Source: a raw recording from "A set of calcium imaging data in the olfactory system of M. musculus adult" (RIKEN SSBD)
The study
In vivo two-photon GCaMP imaging at several stages of the adult mouse olfactory system, comparing activity during nasal airflow (natural breathing, artificial sniffing or continuous flow) and during odors at several dilutions.

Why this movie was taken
It is one trial of a concentration series with valeraldehyde, benzaldehyde and blank (no odor) trials; this one is valeraldehyde 1:900 (inferred from the file label). The mouse is alive and tracheotomized, with artificial sniffing at one cycle per 0.6 s (inferred). GCaMP3 reports calcium in olfactory bulb mitral/tufted cells, inferred to be their dendrites in glomeruli. Both panels show the same 437 x 24 µm strip, 0.66 µm per pixel. Top: gray fluorescence, fixed contrast, lightly smoothed. Bottom: dF/F against the mean of 48-53 s, 4 µm blur: black no change, red +30%, yellow +80%, white +150% or more, blue -25%, cyan -50%. The 207 frames, 0.106 s apart, each average 3 scans and cover 48.0-69.9 s of a 73 s recording. Odor onset was not recorded; about 55 s is inferred from sampled trials of the series; the end is unknown. No motion or bleaching correction; detector offset not subtracted.

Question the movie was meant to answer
Does fluorescence along the strip change around the inferred odor time, and if so where, when and in which direction?

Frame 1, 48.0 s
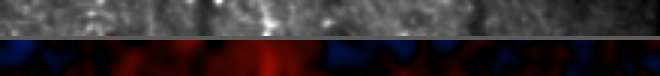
Mitral and tufted cells are the output neurons of the olfactory bulb. Each sends an apical dendrite into one glomerulus, where its tuft receives glutamate from axons of sensory neurons that express the same odorant receptor. Spikes and synaptic input raise calcium in these tufts, and GCaMP3 reports it over tenths of a second. Periglomerular and short-axon cells add inhibition, so a glomerulus can be driven up or pushed down. Mouse glomeruli have a median effective diameter near 78 µm [PMC12686850], so this 437 µm strip probably crosses several. The narrow dark gaps in the neuropil may be blood vessels or borders between glomeruli.

The tracheotomy separates nasal airflow from breathing, and an artificial sniff arrives every 0.6 s. The trial tests which tufts respond when valeraldehyde joins that airflow, probably near 55 s.

The tufts are now in their pre-odor state, but not silent. Calcium is modestly above the baseline mean, by about 10% on average and just under 20% at its strongest, in a stretch around the brightest neuropil. Its strongest part is about 80 µm long, close to one glomerulus. Elsewhere the signal lies within a few percent of the mean. The rise could be sniff-driven input, since airflow itself can excite sensory neurons, or spontaneous bursting of tufted cells; one frame cannot separate these from slight tissue movement or noise.

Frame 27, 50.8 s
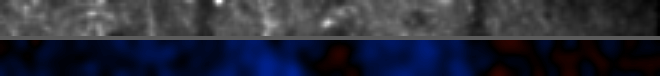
The tufts already follow the artificial sniffs, rising and falling once per cycle around a steady baseline. In the stretch around the brightest neuropil, calcium peaks at 48.1, 48.6, 49.3, 49.9 and 50.4 s, about 0.6 s apart, reaching roughly 4-13% above the mean and falling a few percent below it in between. The neighbouring stretch beside the far gap peaks with it, at about 6-7%. The dip at 50.8 s is simply the next low phase. Airflow-driven input is therefore likely; sensory neurons and bulb output cells are known to lock to sniffing without odor, partly through mechanosensation [PMC7378796]. Pump-linked movement in depth could share the rhythm.

Neighbouring stretches do not all move together. Beyond the far gap the signal swings weakly in opposite phase: it is about 10% high at 48.4 s while the centre is slightly low. Beyond the nearer gap the tufts swing too, less regularly: they are slightly low at 50.3 s, when the centre already rises. This supports the gaps as boundaries between glomeruli with separate inputs, and argues against a uniform brightness change.

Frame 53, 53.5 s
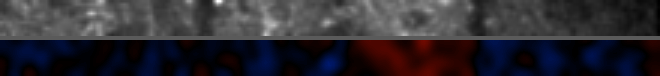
Every sniff now drives calcium in the tufts beside the far gap: GCaMP3 peaks at 51.1, 51.7, 52.4, 52.9 and 53.5 s, each about 7-9% above the mean, with lows 4-8% below it. Their rhythm is steady enough to make airflow the likeliest driver, probably through mechanical excitation of sensory neurons, though pump-linked movement could keep the same rhythm.

The other half of the stretch between the gaps follows in step but weakens, from about 8% at 51.1 s to no rise above baseline at 53.5 s, when only the 80 µm next to the far gap is raised. This stretch is therefore probably two partner glomeruli, driven unequally from sniff to sniff. Beyond the nearer gap the tufts also respond, more erratically: they are low at 51.4 s and rise by 6-9% at 52.4 and 52.9 s. Beyond the far gap the weak swing remains in opposite phase. The rise at 53.5 s precedes the inferred odor onset and matches earlier ones, so it is not evidence of an odor response.

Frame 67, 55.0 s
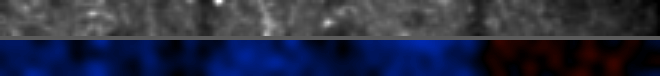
The tufts between the two dark gaps are still following the sniff cycle, with no separable odor response yet. Both probable glomeruli dip at 53.7-53.8 s, rise together by about 7% at 54.1 s, and are low again by 54.4-54.5 s. At 54.6-54.7 s they rise weakly once more, by 5% beside the far gap and only 2% in its partner. These highs and lows keep the phase seen earlier, with unequal drive to the two glomeruli.

The neuropil beyond the nearer gap rises by about 8% at 54.7 s, in step with the glomerulus beside the far gap, so these units share the airflow rhythm even where a gap lies between them.

All of these units then dip at 55.0 s, by about 5-10% on average, while the tissue beyond the far gap does not. That dip falls near the inferred odor onset, but it also falls in the low phase and is hardly deeper than the one at 53.7-53.8 s. Inhibition would need it to persist through following sniffs.

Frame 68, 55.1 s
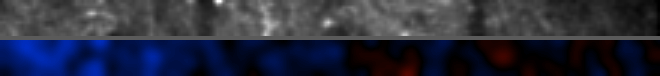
The tufts in the glomerulus beside the far gap have come back from their dip to baseline, while its partner nearer the other gap has recovered only partly, to about 4% below. A return within about 0.1 s argues against sustained odor-evoked inhibition in the recovered glomerulus. It comes late in the low phase, just before the next expected high, so it fits the sniff rhythm. The change is no larger than earlier fluctuations, so it is not yet an excitatory odor response either.

The neuropil beyond the nearer gap does not recover: it sinks to about 8% below baseline beside the gap and 12% at the strip's end, where it is now lower than in any earlier sniff. Weaker sensory drive, lateral inhibition from periglomerular or short-axon cells, or movement in depth could each do this. No unit in the strip is yet strongly active, so such inhibition would have to come from elsewhere. Only persistence through the next sniffs would favour inhibition.

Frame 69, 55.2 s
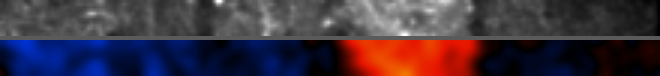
Tufts in the glomerulus beside the far gap have switched on abruptly, the first change clearly beyond the earlier sniff-locked swings. GCaMP3 goes from baseline to about 35% above it on average within one frame, up to roughly 45% in places, across about 80 µm. This is probably the first sniff carrying valeraldehyde: the timing fits the inferred onset and the usual high phase, and the blank trial shows no such rise in this glomerulus. Converging sensory axons probably release glutamate together, and external tufted cells may amplify it, so calcium rises in many tufts at once.

The rise stops at the far gap and, on the other side, where the partner glomerulus begins, which supports two separate inputs. The partner stays about 5% below baseline, although a high is due. Bright structures brighten in place, making movement an unlikely main cause.

The neuropil beyond the nearer gap remains low, but it was low before this rise, so inhibition triggered by this activation cannot have started that dip.

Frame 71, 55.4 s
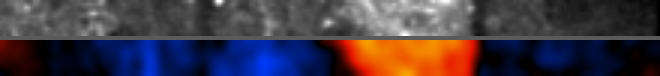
The activated glomerulus climbs further, then eases. GCaMP3 in its mitral/tufted dendrites reaches about 55% above baseline at 55.3 s and slips to 48% at 55.4 s. The peak is several times the earlier sniff-locked rises of about 7-9% and falls in the usual high phase, making a valeraldehyde response more likely, though repetition on later sniffs is still needed. A steep rise and quick peak suggest that one sniff delivered a brief burst of sensory input, with slow indicator kinetics holding the signal up. The active area does not spread, so the input remains confined to one glomerulus.

The partner glomerulus sinks to about 14% below baseline in a phase when it often rises. Lateral inhibition triggered by its active neighbour could contribute, but the partner was already slightly low and its sniff responses had been weakening, so weak drive or movement remains possible.

Beyond the nearer gap, the neuropil at the strip's end returns to baseline or slightly above, probably with this sniff, arguing against sustained inhibition there; tissue closer to the gap stays about 11% low.

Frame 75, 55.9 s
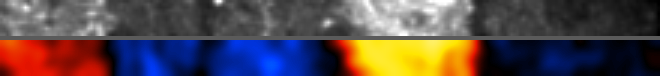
The glomerulus beside the far gap is responding to a second sniff, and a second glomerulus has now joined it. In the first, GCaMP3 eases to 43% at 55.5 s, climbs again from 55.6 s and levels near 78% at 55.8-55.9 s. This step comes about one 0.6 s cycle after the first, making a valeraldehyde response more convincing. The new burst probably adds to calcium signal that has not yet cleared.

Beyond the nearer gap, tufts at the strip's end go from about 5% below baseline at 55.6 s to 13% above at 55.8 s and 25% at 55.9 s, across about 70 µm. Weaker or slower sensory input may need a second sniff to drive them, but the blank trial shows a similar rise here from about the same time, so switching of the airflow or leftover odor could also do it. Their sharp edge shows that the neuropil I treated as one area contains at least two units; the one beside the nearer gap stays about 13% low.

The partner glomerulus stays about 18% below baseline through the usual high phase. It lacks such a sustained low in the blank, so its suppression probably depends on the odor, through lateral inhibition or lost airflow drive.

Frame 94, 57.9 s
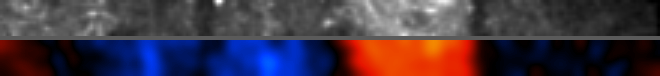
The glomerulus beside the far gap keeps responding across several sniffs, which makes a valeraldehyde response the best explanation. GCaMP3 in its mitral/tufted dendrites peaks at 55.9, 56.5, 57.0 and 57.6 s, at about 78, 80, 73 and 66% above baseline, with lows slipping from 50% to 39% by 57.9 s. Residual calcium and slow indicator clearance probably bridge successive bursts.

The glomerulus at the strip's end peaks at 56.0, 56.5, 57.1 and, weakly, 57.7 s (27, 33, 23 and 10%), then fades almost to baseline. Its bursts come about 0.1 s after those of the first glomerulus, so its input or spiking probably falls later in the sniff. Its fading could reflect receptor adaptation or growing inhibition; in the blank trial its rise lasts much longer, so valeraldehyde may cut it short.

The two units between them stay low throughout, about 12% beside the nearer gap and 19% in the partner, with their sniff swings almost abolished. Structures hold position, strengthening the case for real suppression: lateral inhibition or lost airflow drive. The unit beside the gap also dips by about 8% in the blank, without its strongly active neighbour, so part of its suppression needs no such neighbour.

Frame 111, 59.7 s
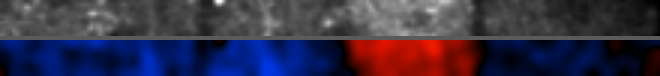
The glomerulus beside the far gap still follows each sniff, but its response is weakening. GCaMP3 in its mitral/tufted dendrites peaks at 58.2, 58.7 and 59.4 s, one cycle apart, with peaks slipping from about 55% to 46% above baseline and lows from 30% to 21%. Calcium signal therefore clears substantially between bursts, though not completely. The bursts peak up to about 0.1 s earlier in the cycle than before the odor, as stronger sensory drive might produce. Receptor adaptation, growing inhibition or falling odor concentration could each produce the decline.

The glomerulus at the strip's end drops below baseline by 58.0 s, but it is not silent: it swings between about 3% and 12% low, still in the later phase of its earlier responses. The partner glomerulus, about 15% low, also keeps a faint ripple of a few percent. Suppression therefore sits on top of residual sniff drive, and the differing phases argue against one pump-linked movement as the cause. The unit beside the nearer gap stays about 14% low with little swing. The partner has eased only slightly as the active glomerulus weakens, so suppression does not simply scale with that neighbour's activity. Beyond the far gap, the neuropil is only about 4% low.

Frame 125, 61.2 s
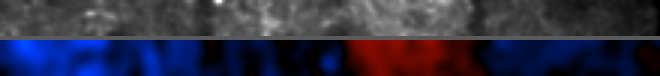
The glomerulus beside the far gap answers two more sniffs, then its response begins to fail. GCaMP3 in its mitral/tufted dendrites reaches about 40% above baseline at 60.0 s and 37% at 60.6 s, with lows of about 12% at 60.3 and 61.0 s. The next burst is stunted: it reaches only 19% at 61.1 s and is back to 12% by 61.2 s, when calcium should be near its peak. Odor leaving the airflow is the simplest explanation, because the valeraldehyde, benzaldehyde and blank trials I compared also change near this time; a weak burst or adaptation could contribute.

The partner glomerulus, which has rippled between about 8% and 19% low with the sniffs, jumps from 14% to 3% below baseline between 61.1 and 61.2 s. This could be its airflow response returning, in the usual high phase, or release from lateral inhibition as its neighbour quiets. However, the neighbour was just as weak at 60.3 s without such recovery, which fits returning sensory drive better. Recovery must outlast this sniff to count.

Beyond the nearer gap, the first unit stays about 11% low and the strip's end sinks to 17%, so the recovery is so far local.

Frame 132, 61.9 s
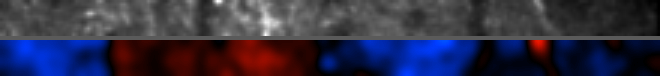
The odor-driven response has collapsed, while airflow-locked activity returns in the units it had suppressed. In the glomerulus beside the far gap, GCaMP3 falls from about 12% above baseline to baseline by 61.3-61.4 s, then to about 15% below at 61.8-61.9 s, with no burst on the due sniff. Valeraldehyde has probably left the airflow. Receptor adaptation, afterhyperpolarization or inhibition from reactivated neighbours could explain the undershoot.

The partner glomerulus rises to about 7% at 61.3 s, dips to 7% below at 61.6 s and climbs to about 10% at 61.8-61.9 s, in the pre-odor high phase. Its recovery therefore outlasts one sniff, favouring release from suppression or returning sensory drive. The unit beyond the nearer gap joins it, from 11% low to baseline by 61.4 s and about 9% above at 61.8 s, so that recovery was less local than I suggested. The strip's end stays 15-20% low.

Beyond the far gap, a thin process, probably a dendrite, brightens from 61.4 s and stays bright. Neighbouring neuropil does not brighten with it and weaker brightening at this stage occurs in other odor trials but not in the blank, so calcium entry after odor removal is likelier than a focus shift.

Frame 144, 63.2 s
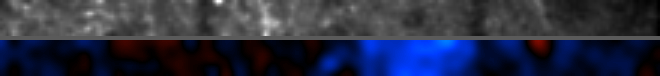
Airflow-locked activity is re-established in the partner glomerulus, while the glomerulus that responded most to valeraldehyde stays silenced. GCaMP3 in the partner's mitral/tufted dendrites falls to about 5% below baseline at 62.1 s, rises to about 11% above it at 62.4-62.6 s, dips at 62.8 s and recovers to 5% at 63.1 s. The pre-odor phase and amplitude have returned. The unit beyond the nearer gap follows the same cycles but less strongly, reaching baseline at 62.4 s and 5% at 63.1 s.

The previously excited glomerulus beside the far gap sinks slowly from about 15% to 20% below baseline through both highs and lows of its partner, with no sniff swing. This weakens my suggestion that reactivated neighbours cause its undershoot. Adapted sensory neurons, which would answer airflow poorly too, or lasting presynaptic inhibition of their axons fit better, though a focus shift remains possible.

At the strip's end, the other excited unit stays about 10-15% low until 63.1 s, then returns near baseline at 63.2 s. One frame cannot establish recovery. The thin process beyond the far gap stays bright without following sniffs.

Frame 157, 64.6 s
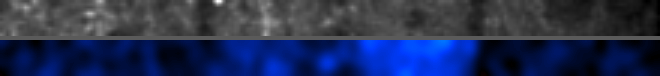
The glomerulus that responded most to valeraldehyde remains silenced while its neighbours answer sniffs, so its undershoot has outlasted several airflow cycles. GCaMP3 in its mitral/tufted dendrites stays about 21% below baseline, without sniff swings. The thin process beyond the far gap switches off between 63.6 and 63.8 s, after about 2.4 s. If a focus shift had brightened it, that shift has reversed without restoring the glomerulus, so depressed sensory input or lasting inhibition becomes more likely; a lone dendrite firing after odor removal is the better reading.

The partner glomerulus rises to about 6% at 63.6 s, falls to 8% below at 63.9-64.0 s, recovers weakly to 3% at 64.2 s and is 12% low by 64.6 s. This keeps the sniff phase, but with modest and unequal drive.

The unit beyond the nearer gap peaks about 0.1 s after the partner: 13% at 63.7 s, still 9% at 63.8 s, and only 2% at 64.4 s. Its input or spiking probably falls slightly later in the sniff, so the gap again looks like a functional border. The strip's end wavers between about 2% and 10% low, so its recovery is partial and unsteady.

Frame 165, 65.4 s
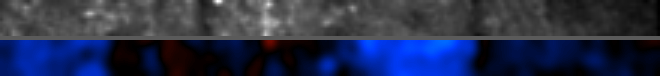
Airflow still drives the two units that the odor had suppressed, while the glomerulus the odor excited most stays silent. In the partner glomerulus and the unit beyond the nearer gap, GCaMP3 in mitral/tufted dendrites is 4-7% below baseline at 64.7 s, rises together to about 6-7% above by 64.9 s, and is back below it by 65.1 s. The next cycle brings the two only to about baseline at 65.4 s. This joint peak weakens my idea that the two units receive input at clearly different times.

The glomerulus beside the far gap remains about 21% low through both cycles, without swings. The strip's end is unsteady: about 11% low at 64.9 s, 6% at 65.1 s and 14% at 65.4 s. The rise at 64.9 s stops sharply at both their borders, which argues against a focus shift as the cause of the silence. That pattern suits adaptation of the sensory neurons valeraldehyde excited, or lasting presynaptic inhibition of their axons. The quick fall is short for GCaMP3, so slight pump-linked movement may contribute.

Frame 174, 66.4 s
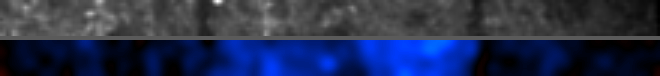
Airflow still reaches the units valeraldehyde had suppressed, but now mainly one of them. In the unit beyond the nearer gap, GCaMP3 in mitral/tufted dendrites is about 6% below baseline at 65.7 s, rises across its full width to 7-9% above at 66.0-66.1 s, in the usual high phase, and is 4% below by 66.4 s. The partner glomerulus climbs only to 3% below baseline at 66.0 s, then drops to 15% low, its deepest since the odor response ended. The rise ends near the gap, supporting separate inputs of unequal strength.

At the strip's end, tufts stay about 12-15% low until 65.9 s, then return to 3-4% low at 66.2-66.4 s, as their neighbour fades. This could be a late sniff response or waning adaptation or inhibition. Similar approaches to baseline at 63.2 and 64.3 s did not hold, so this one cannot yet count as recovery. The glomerulus beside the far gap stays about 21% low without sniff swings.

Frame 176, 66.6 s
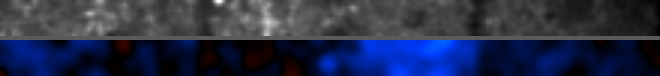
Another sniff is probably reaching the partner glomerulus, while the odor-excited units still show no lasting recovery. GCaMP3 in the partner's mitral/tufted dendrites climbs from 15% below baseline at 66.4 s to baseline at 66.6 s, as the usual high phase begins. The bright process within it, probably a dendrite, brightens over the same 0.2 s. The unit beyond the nearer gap dips to 8% low at 66.5 s and returns only to 3% low, so sniff drive remains uneven between the two or arrives slightly later there. The bright structure at their border with the silent glomerulus holds its position within its usual jitter, so sideways movement does not explain the rise.

At the strip's end, tufts slip back to about 8% low, so the approach to baseline at 66.4 s did not last. The glomerulus beside the far gap stays about 20% low with its border unchanged, consistent with lasting adaptation or presynaptic inhibition of its sensory input.

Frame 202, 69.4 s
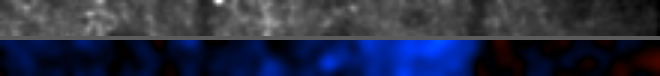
Airflow drives the two units valeraldehyde had suppressed on nearly every sniff, and the glomerulus it excited most begins, faintly, to answer again. In the partner glomerulus, GCaMP3 in mitral/tufted dendrites peaks at 66.7, 67.2, 67.9, 68.5 and 69.0 s, at 3, 6, 1, 13 and 11% above baseline. In the unit beyond the nearer gap the peaks come at the same time or about 0.1 s later; that unit dominates at 67.9 s (12%) and matches the partner at 68.6 s (12%). Drive thus still shifts between them from sniff to sniff, supporting separate inputs. Both are low at 67.0, 67.6 and 69.4 s, in the low phase.

The glomerulus beside the far gap eases from about 20% to 15-18% below baseline. From 67.8 s small rises of about 2-4% reappear at 67.9, 68.5 and 69.1 s, in its pre-odor phase. Returning sensory responsiveness after adaptation, or fading presynaptic inhibition, would both do this; neither focus drift nor bleaching would readily restore the sniff rhythm. The strip's end wavers between about 3% and 13% low without a firm rhythm, so its recovery is unproven.

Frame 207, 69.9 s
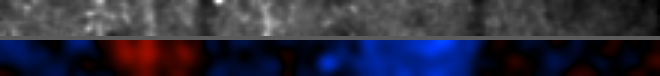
The last sniff drives both units that valeraldehyde had suppressed, with slightly different time courses, and reaches the silenced glomerulus weakly. In the partner glomerulus, GCaMP3 in mitral/tufted dendrites starts rising at 69.5-69.6 s, reaches about 8% above baseline at 69.7 s and is slightly below it by 69.9 s. The unit beyond the nearer gap peaks about 0.1 s later, at 20%, and is still 11% up at 69.9 s. This fits the usual high phase and supports my idea of slightly later input there, though the lag is small and varies between sniffs.

The glomerulus beside the far gap rises from 18% to 12% below baseline at 69.7-69.8 s and slips to 15% by 69.9 s. This is small, but it is the fourth such rise in a row at its pre-odor phase and the largest, so airflow drive is probably returning there. The strip's end is only about 3-8% low. Airflow drive is thus restored unevenly: nearly normal in the suppressed units, still weak in the glomerulus valeraldehyde excited, as expected if its sensory input is slowly recovering from adaptation or presynaptic inhibition.

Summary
Mitral/tufted dendrites receive sensory axon input within glomeruli, while local interneurons can inhibit them; GCaMP3 reports the resulting calcium. Before odor (48-55 s), the central units rose and fell with nearly every 0.6 s sniff, usually by less than 10% either way. At 55.2 s, the glomerulus beside the far gap rose about 35% within one frame, then followed each sniff, peaking near 80% at 55.9-56.5 s and weakening to peaks of 37% by 60.6 s. The strip's end joined at 55.8 s, about 0.1 s later in each sniff, faded by 57.9 s and then swung below baseline. The two units between them stayed about 12-19% low, with sniff swings nearly abolished. At 61.2-61.9 s the pattern reversed: the main response collapsed to 15% below baseline, the middle units regained sniff-locked rises, and a thin process beyond the far gap lit up for about 2.4 s. The formerly excited glomerulus sank to about 21% low without swings, then eased from about 67 s, with small sniff rises returning by 68 s. Valeraldehyde thus probably excited one glomerulus strongly, suppressed others, and left a slowly fading after-effect.

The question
Yes, fluorescence changes near the inferred odor time, in both directions. At 55.2 s it rises across about 80 µm beside the far gap; 55.8-55.9 s adds a smaller, briefer rise at the strip's end. The units between fail to rise with the same sniff and stay low until about 61.2 s. The blank trial separates these. It lacks the main rise, the partner's lasting suppression and the after-effect, and valeraldehyde at 1:2700 gives a weaker version of the main rise (49% against 80%), so these are well supported as odor effects. The blank does show a rise at the strip's end (up to about 25%) and a dip of about 8% beyond the nearer gap, so those two cannot be credited to valeraldehyde alone; leftover odor or a change in airflow is possible. Odor timing is inferred, each condition is one trial, and the uncorrected detector offset means true fractional changes may be larger.

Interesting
1. The most excited glomerulus loses its sniff swings for about 6 s while its neighbours respond, then starts to regain them. At 1:2700 the loss is shallower and recovers sooner, and the blank has none, so it scales with prior excitation rather than with focus or bleaching. After longer odors, habituation has been traced to the sensory neurons rather than to the bulb [PMC4585128], which favours adaptation over presynaptic inhibition. I am confident of the silence, less of the cause. Image axonal calcium and glutamate release, vary odor duration, and block GABA-B receptors.

2. The partner is suppressed almost equally at 1:900 and 1:2700 (about 19% and 16%), although its neighbour's response halves. That is hard to explain by lateral inhibition from this neighbour alone. Suppressed mitral/tufted calcium elsewhere nearly always comes with reduced glutamate input [PMC8059884], so valeraldehyde may reduce the sensory drive itself. Confidence is moderate. Image glutamate on these dendrites and calcium in the axons, and silence short-axon cells.

3. The strip's end responds about 0.1 s later in the sniff than the first glomerulus, and its small swings continue after the mean falls below baseline. Suppression seems to lower its level without removing its timing. Confidence is low, because the blank also excites it. Align repeated trials to recorded sniff and valve signals, and interleave clean blanks.

